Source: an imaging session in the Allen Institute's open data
# Strong gratings quieten most inhibitory neurons in one column of visual cortex, and fast ones rouse a few after a long delay

One might expect inhibitory neurons to work hardest when the visual input is strongest. In this mouse, four in five did the reverse, responding more to a faint pattern than to a bold one. Most were busy even in front of a blank grey screen, and the bold pattern turned them down. Strong patterns recruited a minority, which divided by speed: some cells answered slow motion and others very fast motion. Sixteen cells were stranger still. They stayed quiet for the first second of a fast-moving pattern and then surged, although nothing about the stimulus had changed.

## The circuit and the experiment

The upper layers of primary visual cortex hold several families of inhibitory neuron. Parvalbumin (PV) cells inhibit the cell bodies of excitatory neurons. Somatostatin (SST) cells inhibit dendrites, and also most other inhibitory cells. VIP cells mainly inhibit SST cells, which inhibit them in return. Lamp5 and Sncg cells make up most of the rest, including much of layer 1.

Here the calcium indicator jGCaMP8s was targeted to all the families, so they could be watched together but not told apart. The recording followed 473 cells in a five-month-old female, in eight planes from 41 to 354 µm deep, through a column 400 µm wide. That reaches from layer 1 to about the top of layer 4. The neuropil, the mesh of fibres around the cells, also glows, and an estimate of its light is subtracted from each cell's signal.

The mouse belonged to a study of learning, but on this day she had no task. She watched 1,094 drifting gratings, which presumably filled the screen, each shown for 2 s in one of eight directions, with 1 s of grey between. In two blocks the stripes drifted at 1 Hz (25 degrees per second) and contrast varied from 5% to 80%. In two others contrast stayed at 80% and the drift rate varied from 1 to 15 Hz (375 degrees per second). Six minutes of grey divided the hour in half. She ran for 78% of the time, typically at 44 cm/s, so this is mostly a portrait of an active animal's cortex.

Responses are given in points, meaning percentage points of a cell's baseline fluorescence (% ΔF/F). Unless stated otherwise, they compare the grating's last second with the moment before it appeared, when the previous grating's effect still lingered. All numbers come from this one session. Every match to a cell family is a guess.

## Most inhibitory cells are turned down by strong contrast

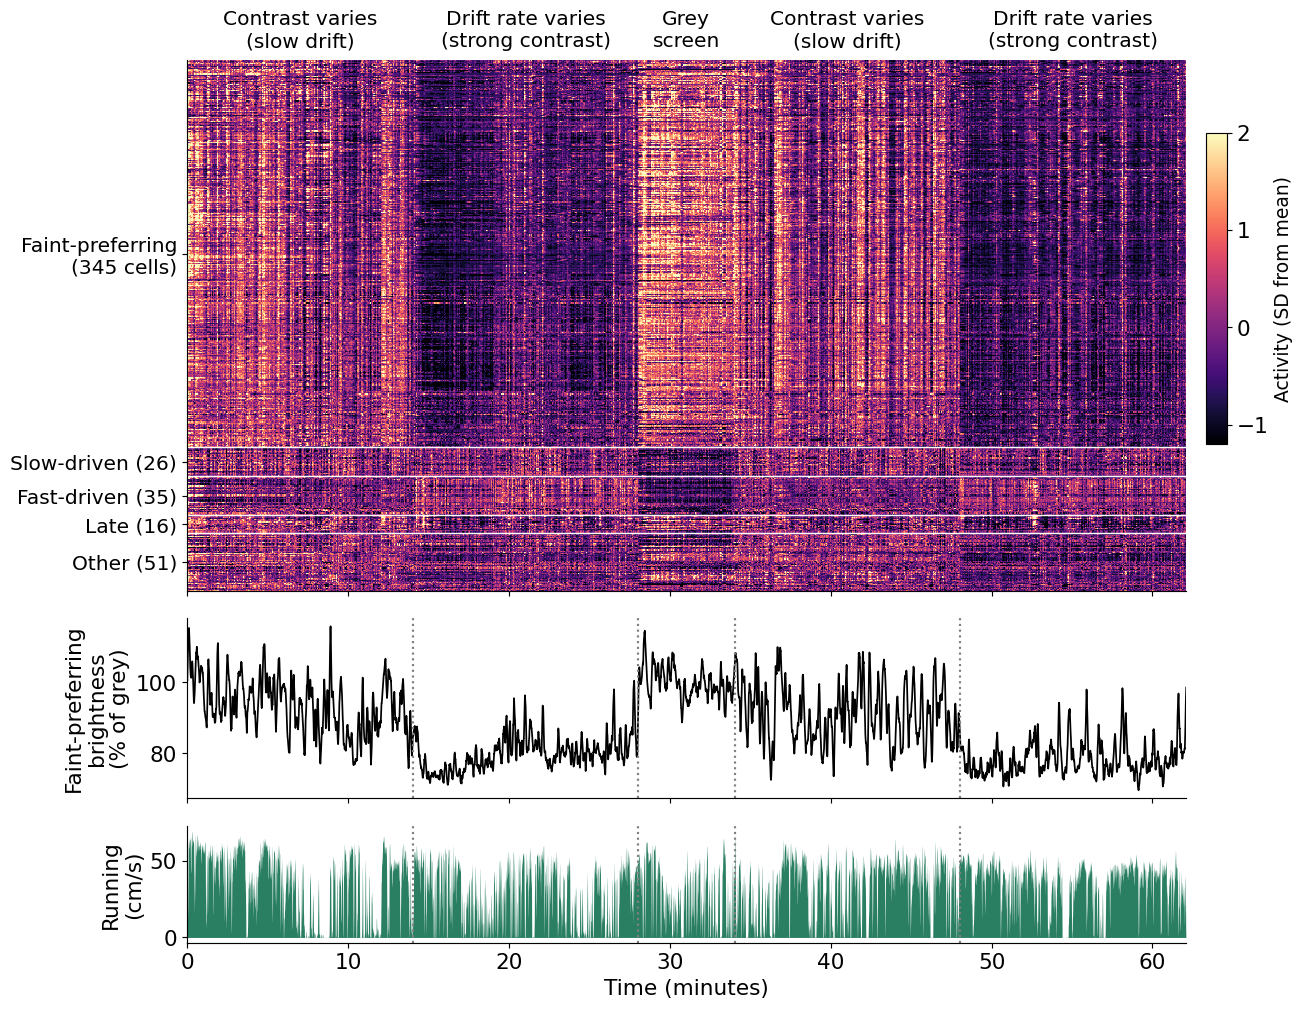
The figure shows the whole hour, one row per cell. Most of the population lights up when the screen goes grey and dims during the blocks of strong gratings. In all, 371 cells (78%) were more active during grey than during either of those blocks. The count was 370 when only periods of running were compared.

Interleaved trials agree. Of the 473 cells, 376 (79%) responded less to 80% contrast than to 5%, and only 48 (10%) responded more. The majority was about 75% with all neuropil light subtracted, and about 60% when judged by inferred firing. Setting aside 31 of the 376 that fast motion excited leaves 345, called faint-preferring here. Their signal rose by 14 points at 5% contrast, was unchanged at 20%, and fell by 12 points at 80%. The reversal held both in steady running and when the mouse was nearly still.

Part of the rise at 5% was recovery from the previous grating. Compared with 14 blank trials, and allowing for the starting level, the faint grating added about 9 points. That brought the typical cell up to its level during the long grey period, but no higher.

These cells have plenty of activity to lose. During grey, the typical one stayed measurably above its suppressed level for 86% of the time. On that plateau rode about eight large calcium transients a minute, each about 44 points high and a second wide. Blocks of strong gratings dimmed the typical cell by a fifth and cut its inferred firing to roughly 30% of the grey level. Once a grating ended, the group needed about 1.6 s to recover halfway, so the one-second gaps never let it recover fully.

VIP cells are known to favour faint gratings and to be suppressed by strong ones, while SST cells do the opposite (Millman et al., 2020, eLife). The surprise is the size of the group. VIP cells make up only about a fifth of the inhibitory neurons in these layers (Mesik et al., 2015, Frontiers in Neural Circuits). With half-second gratings up to 60 degrees wide, most inhibitory families were mainly excited, and only Sncg cells were uniformly suppressed (Bugeon et al., 2022, Nature).

The suppression here therefore probably spans several families, even if labelling and detection favoured VIP cells. It was slow to arrive. At 80% contrast the group took about 0.45 s to fall below its starting level, after a small rise that may be mostly neuropil light and continuing recovery. The delay suggests a network effect. A large, sustained grating may recruit enough SST inhibition to quieten both the other inhibitory cells and the excitatory cells that feed them.

## The cells that strong gratings excite divide by speed

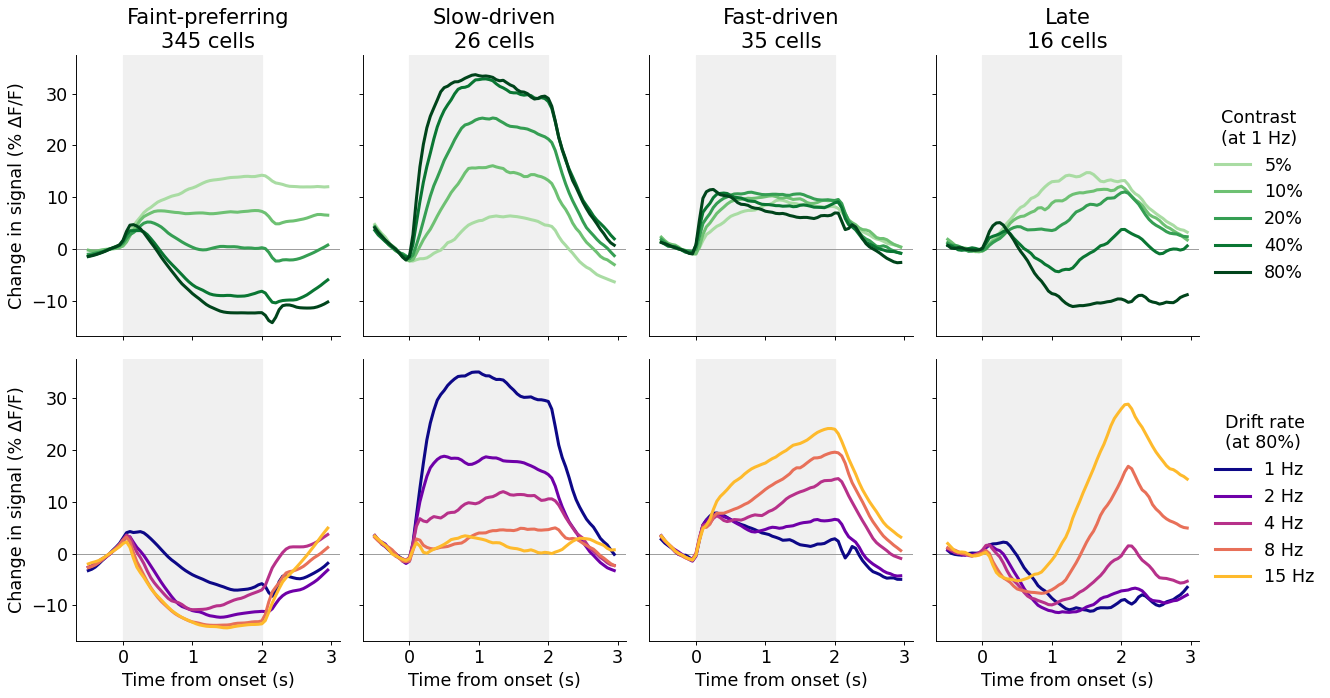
Each column shows the mean of one group, with the grating's presence shaded. The upper row varies contrast and the lower row varies drift rate.

Twenty-six slow-driven cells grew more active with contrast, from 6 points at 5% to about 31 points at 40% and 80%. They reached half their peak in about 0.25 s. Speed almost abolished their response, which was 32 points at 1 Hz, 11 at 4 Hz and 1 at 15 Hz.

Another 51 cells were excited at 15 Hz and preferred it to 1 Hz. Thirty-five of them, the fast-driven cells, responded fairly promptly, reaching half their peak in a median of 0.4 s. With slow gratings this group gave only 7 to 10 points, whatever the contrast. The other 16 are the late cells described below. Both prompt groups lay mostly deep: 20 of the 26 slow-driven and 29 of the 35 fast-driven cells were below 200 µm, against half of all cells. A further 51 cells fitted no group.

Few cells favoured a middle speed. About 105 rose above their grey-screen level at one or more drift rates. Roughly 40% of these peaked at 1 Hz, 45% at 15 Hz, and only 15% at the three rates between. The true optima may lie outside the range tested, and with only one stripe width, speed cannot be told from flicker rate. Cells' preferences for slow or fast motion correlated at 0.97 between the two halves of the session, and none crossed between the slow and fast groups.

The slow-driven cells behave as SST cells are expected to. The fast-driven cells could be PV cells, or a second kind of SST cell. Either way, the likely basis is that the two groups draw on excitatory inputs tuned to different speeds. Slow and fast motion thus recruit largely different inhibitory cells.

## The fastest gratings suppress the majority while the slow-driven cells idle

A grating at 15 Hz might be expected to blur and act like a faint one. For the slow-driven cells it did, leaving them at about their grey-screen level. If those cells alone held the majority down, fast gratings should have released it.

Instead the faint-preferring cells fell further. Within the same blocks they lost 14 points at 15 Hz and 6 points at 1 Hz. They also fell sooner, completing half the drop in 0.4 s instead of 0.85 s. Individually, 207 of them were lower at 15 Hz than at 1 Hz, and only 21 were higher.

One reading is that fast-driven cells take over the job of suppression as speed rises. Single trials cannot settle this, because shared neuropil light makes cells appear to fluctuate together. Across repeats of the same grating, with running speed allowed for, the majority's correlation with the slow-driven cells was near zero, but about −0.4 with all neuropil light subtracted. Its correlation with the fast-driven cells fell from about 0.6 to 0.1, without turning negative.

The slow-driven cells may therefore help to suppress the majority during slow motion, but nothing here shows that the fast-driven cells do so during fast motion. The inhibition could come from cells below the imaged planes. The results also fit a loss of excitation, in which fast gratings quieten the local excitatory cells on which the majority depends. Those cells were not recorded.

## Sixteen cells wait more than a second, then surge

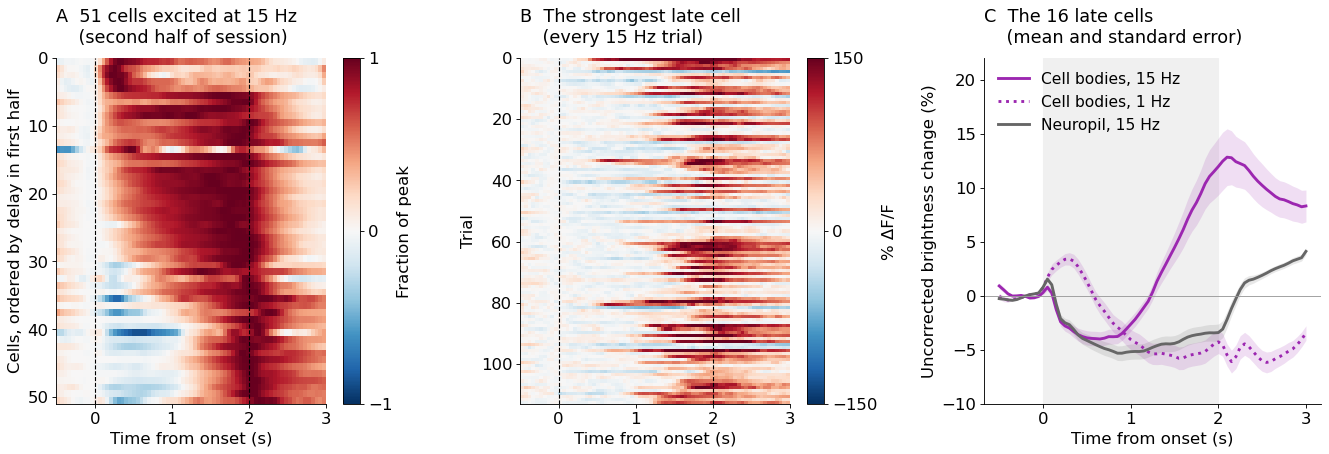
Among the 51 cells excited at 15 Hz, the time to half peak ranged from 0.1 to 1.9 s (panel A). The 16 slowest had a median of 1.6 s. For the first second the group stayed at or below its starting level, and then it climbed until the grating ended. The delay was a stable trait: all 15 cells that took over 1.2 s in the first half of the session did so again in the second.

With slow gratings these cells passed for members of the majority. Fifteen preferred faint contrast, and 14 were suppressed by a strong 1 Hz grating. Speed reversed the sign of their response. Around the end of the grating they stood 10 points below their starting level at 1 Hz, about level at 4 Hz, 12 points above at 8 Hz and 25 points above at 15 Hz.

The smooth average hides abrupt events. The strongest cell switched on at a different moment on each trial, and sometimes not at all (panel B). The typical late cell surged on about half of the 113 fastest trials, and the group as a whole on 83%. The group surged for every direction of motion, although about half of its cells favoured some directions over others.

The surge belongs to the cells themselves. Their uncorrected brightness rose by 11% while the neuropil around them was still 2.5% below its starting level (panel C). They lay in six planes, at least 36 µm apart sideways, so no cell was counted twice. The surge began before the grating ended and did not follow changes in running speed. It kept about 70% of its size when the mouse was nearly still. Nor can the indicator explain the wait, since other cells reported the same grating within 0.1 s.

Late cells are probably the extreme of a wider tendency, and about twice as many qualify if judged only around the grating's end. About 50 faint-preferring cells turned upward late in the 15 Hz grating, against almost none at 1 Hz. This partial escape from suppression was commonest at 4 Hz, where about 130 showed it, so it is not peculiar to the fastest motion. The late cells also made a climb about a fifth as large during slow gratings of middling contrast.

In other work, VIP cells, PV cells and some SST cells gain strength over seconds of strong stimulation (Heintz et al., 2022, Nature Communications). A plausible mechanism here is a contest between two inputs. Fast motion may deliver both excitation and inhibition, with the inhibition tiring or the excitation building until the cell crosses threshold. That would explain the variable, sudden onset. A slow arousal signal set off by the flicker is also possible. In either case, the first half second alone would have classed most of these cells as suppressed or unresponsive.

## Cells near the surface give way at lower contrast

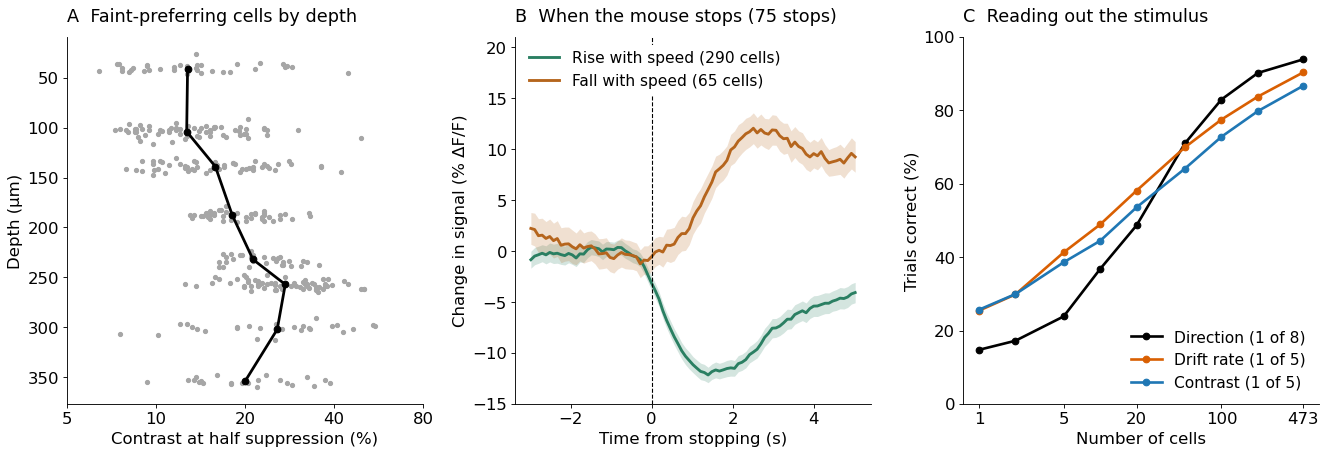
The faint-preferring cells did not all yield at the same contrast (panel A). At 41 to 104 µm, the median cell had fallen halfway from its best response to its 80% response by 13% contrast. At 139 to 188 µm this took 17%, and at 232 to 302 µm about 25%. The trend did not continue into the deepest plane, where 22 such cells gave 20%.

Each cell largely kept its place in this order between the halves of the session (rank correlation 0.81). The gradient appeared with or without subtraction of neuropil, and among the brightest cells alone. As contrast rises, then, suppression takes hold at the top of the column first. At intermediate contrasts the upper cells have mostly given way while the deeper ones are still working.

A changing mix of families could produce this, with VIP and Lamp5 cells giving way to PV cells with depth. Cell size is only weak evidence for it. Faint-preferring cells were about 15 µm across below 200 µm and 12 µm at 104 to 188 µm, but 14 µm in the top plane. Within a plane, size did not consistently predict the threshold.

Position itself may matter: deeper cells lie closer to the main visual input, and shallow ones lie among the ascending axons of SST cells. The gradient could also be inherited, since excitatory cells that prefer faint gratings are commoner in layer 2/3 than in deeper layers (Millman et al., 2020).

## Running amplifies the slow-driven cells and splits the rest

Running raises the activity of many inhibitory cells during visual stimulation (Pakan et al., 2016, eLife), and it did so here. When the mouse set off after a pause, 397 cells (84%) brightened. All 26 slow-driven cells responded more strongly during running, by 37 points on average against 15 at rest. This matches the reported boost of SST responses to large stimuli (Dipoppa et al., 2018, Neuron).

For the faint-preferring group, the screen mattered far more than the legs. Contrast and drift rate explained 63% of the trial-to-trial variance in its mean activity, and running explained no more than 5%. A mouse that rested for longer might show a different balance.

Once the stimulus was allowed for, 290 cells (61%) rose with running speed and 65 (14%) fell. The two sets parted when the mouse stopped (panel B). The first dropped by 12 points within 1.4 s, and the second climbed by 12 points over 2.5 s. Cells of the second kind were commonest in layer 1 (13 of 48) and in the deepest plane (14 of 46), and nearly absent at 232 to 257 µm (2 of 129). Their number is uncertain, because only 37 of the 65 were brighter at rest before subtraction of neuropil.

The population mean tracked speed poorly (correlation 0.16), both because the gratings dominated it and because cells disagreed. A weighted sum of all cells nevertheless predicted 74% of the variance in speed in held-out stretches, and 50 cells predicted 46%. The neuropil did nearly as well (69%), so the signal is widespread and may include movement of the tissue. Inhibitory subtypes are known to differ in whether alertness excites or quietens them (Bugeon et al., 2022). Opposite responses to a shared signal such as acetylcholine are a plausible cause of the split here.

## Broadly tuned cells still report direction, even at 5% contrast

These cells were not sparse. The median lifetime sparseness was 0.48, on a scale where 0 means equal activity for every grating and 1 means activity for only one. Yet 355 cells (75%) had a reliable bias for the direction of strong, slow gratings. Direction explained 30% of the trial-to-trial variance in a typical slow-driven cell and 8% in a faint-preferring one.

Among 257 cells tuned in the first half of the session, tuning curves matched those of the second half with a median correlation of 0.82. Only 41% kept exactly the same best direction, but 69% kept the same axis of motion.

These biases add up (panel C). A linear readout, trained on one half of the session and tested on the other, named the direction on 49% of trials from 20 random cells, 83% from 100 and 94% from all. Chance was 12.5%. Fifteen slow-driven cells gave 72%, whereas fifteen faint-preferring cells gave 32%. Five random cells could tell 5% from 80% contrast on 84% of trials.

Remarkably, direction was as legible in the faintest gratings as in the strongest. With training limited to one contrast, accuracy was 68% at 5% contrast and 69% at 80%. The pattern changed along the way, since a readout trained at one extreme managed only 32 to 41% at the other.

At low contrast, the faint-preferring group responded most to what was probably front-to-back motion, the bias Millman and colleagues found in VIP cells. The bias was unsteady. This direction was best for over half of these cells in the first half of the session, but for under a third in the second.

The cells probably inherit their biases by pooling unevenly from sharply tuned excitatory neighbours. Their accuracy at 5% contrast implies that a very faint pattern already engages this circuit in an orderly way.

## What remains open

In this column, a stronger or faster stimulus changed which inhibitory cells were active, and lowered the activity of most. That need not mean less inhibition of excitatory cells, because a few strongly connected neurons could outweigh many quiet ones. Calcium is also an indirect measure, and it may under-report changes in cells that fire very fast.

No pupil or eye measurements were available, so arousal and eye movements remain possible contributors to the late surge and to the direction signal. The logged stimulus times ran a fixed 20 s early, and the identity of each grating was inferred from its order in the stimulus list and checked against the responses. The most useful next fact would be the molecular identity of the late cells, which would show whether they are one type or a behaviour that several types share.

